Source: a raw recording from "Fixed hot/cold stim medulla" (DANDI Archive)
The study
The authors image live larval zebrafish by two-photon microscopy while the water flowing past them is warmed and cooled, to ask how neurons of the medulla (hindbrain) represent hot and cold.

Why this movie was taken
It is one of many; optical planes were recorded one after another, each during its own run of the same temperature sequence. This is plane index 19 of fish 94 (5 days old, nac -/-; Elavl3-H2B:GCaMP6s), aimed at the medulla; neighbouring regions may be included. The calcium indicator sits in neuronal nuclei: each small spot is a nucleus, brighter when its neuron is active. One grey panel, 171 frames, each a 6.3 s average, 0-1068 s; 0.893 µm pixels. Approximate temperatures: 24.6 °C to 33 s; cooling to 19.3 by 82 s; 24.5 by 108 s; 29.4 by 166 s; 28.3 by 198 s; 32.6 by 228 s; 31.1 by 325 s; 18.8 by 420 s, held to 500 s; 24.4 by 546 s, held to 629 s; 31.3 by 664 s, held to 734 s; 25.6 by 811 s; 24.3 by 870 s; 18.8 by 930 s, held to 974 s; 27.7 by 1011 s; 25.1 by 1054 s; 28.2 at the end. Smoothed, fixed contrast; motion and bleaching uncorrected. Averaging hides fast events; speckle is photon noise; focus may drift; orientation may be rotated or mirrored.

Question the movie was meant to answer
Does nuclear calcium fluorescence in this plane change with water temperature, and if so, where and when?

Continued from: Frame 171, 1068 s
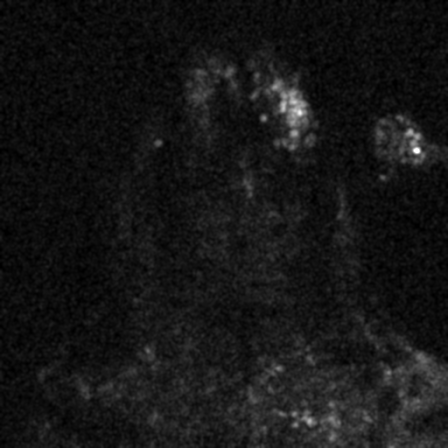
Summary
Known from other work, cranial sensory neurons carry warming and cooling signals into the hindbrain, where circuits transform them to guide swimming. Here, nuclear GCaMP6s reports slow changes in neurons of a plane in or near the medulla.

A paired midline group, faint at 0 s, brightened several-fold during the first cooling (50-82 s, with a one-frame dip at 69 s). It was absent in heat (220 s), rose again during cooling from about 358 s, and faded only gradually through the 19 °C hold (440-503 s). Rewarming left it indistinct by 553 s. It returned from 792 s, persisted through slow cooling (886 s), strengthened on the steep ramp (892-917 s), and was lost on rewarming by 999 s. A patch just caudal to it also rose with cooling but faded earlier, before or as each later cold hold began. A small rostral cluster beside the midline did the opposite, brightening briefly on warming (157-170, 207-226, 641-666 and 1068 s).

The probable ganglion, which lies too far caudally to be the trigeminal, also brightened on average during all three main coolings (by roughly a third, a half and a quarter), but rose on warming to 29 °C and dimmed in the last mild cooling. Different nuclei entered and left focus with temperature, so movement explains part of these changes.

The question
Partly. Fluorescence changes with temperature, most convincingly in the midline pair: indistinct or absent at 220, 553-635 and 999-1068 s, distinct at 364-503 and 792-974 s. The patch follows cooling more transiently (371-402, 836-924 s). Both curved bands in the caudal medulla brighten as soon as cooling from heat begins (327-346, 754-773 s), and many neurons in the broad rostral tissue on the ganglion side are brighter in cool periods. Warming from about 25-29 °C toward 28-32 °C evokes the rostral cluster, which fades within about 40 s even when the heat is held, so I found a transient but no convincing sustained heat response. Mean fluorescence also rose on cooling in two other planes of this fish and in two other fish given the same sequence.

Whether this reflects neural tuning remains unproven. The brain slides by up to 3-5 µm in proportion to the rate of temperature change and relaxes in holds, so motion could mimic a rate signal; a lone nucleus on the lateral edge returns in warmth at 220 and 1068 s. Yet with the brain back near its resting position, the pair still differs about fivefold between heat and the cold hold, and the first cooling recruited it almost fully with only about 1 µm of slide. Motion correction with neighbouring planes is needed.

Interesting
1. The midline pair depends on thermal history: near 24-25 °C it is distinct after heat (870 s) but not after cold (629, 1055 s). It could encode cold relative to recent warmth, with slow adaptation. Moderate confidence; mount hysteresis is the rival, and whole-tissue fluorescence shows this difference weakly or not at all in the other recordings. Test: approach one temperature from both directions, with volumetric imaging and a calcium-insensitive nuclear marker.

2. The pair outlasts the patch caudal to it in both later cold steps. They could separate a sustained cold signal from a cooling-rate signal. Low to moderate confidence, because the brain slides back then. Test: vary ramp speed and end temperature independently while recording tail movements, since swim commands could contribute.

3. The same few rostral nuclei answer four warmings and adapt quickly. They stay dark or nearly so when the water rewarms from cold to 24-28 °C (528-553, 999-1024 s), although the brain slides as far. This could be a signal for heating into warmth. Moderate confidence; depth is the rival. Test: warm at several rates from several starting temperatures.

4. Rostral neurons are brighter on the ganglion side, and the bias grows with cooling (about 1.5-fold at baseline, 2.4-fold at the peaks, 1.6-fold in heat). It could be lateralised activity, such as a turning bias; tilt might instead place different cell groups in each half. Low confidence. Test: level the plane, record tail direction and compare fish.

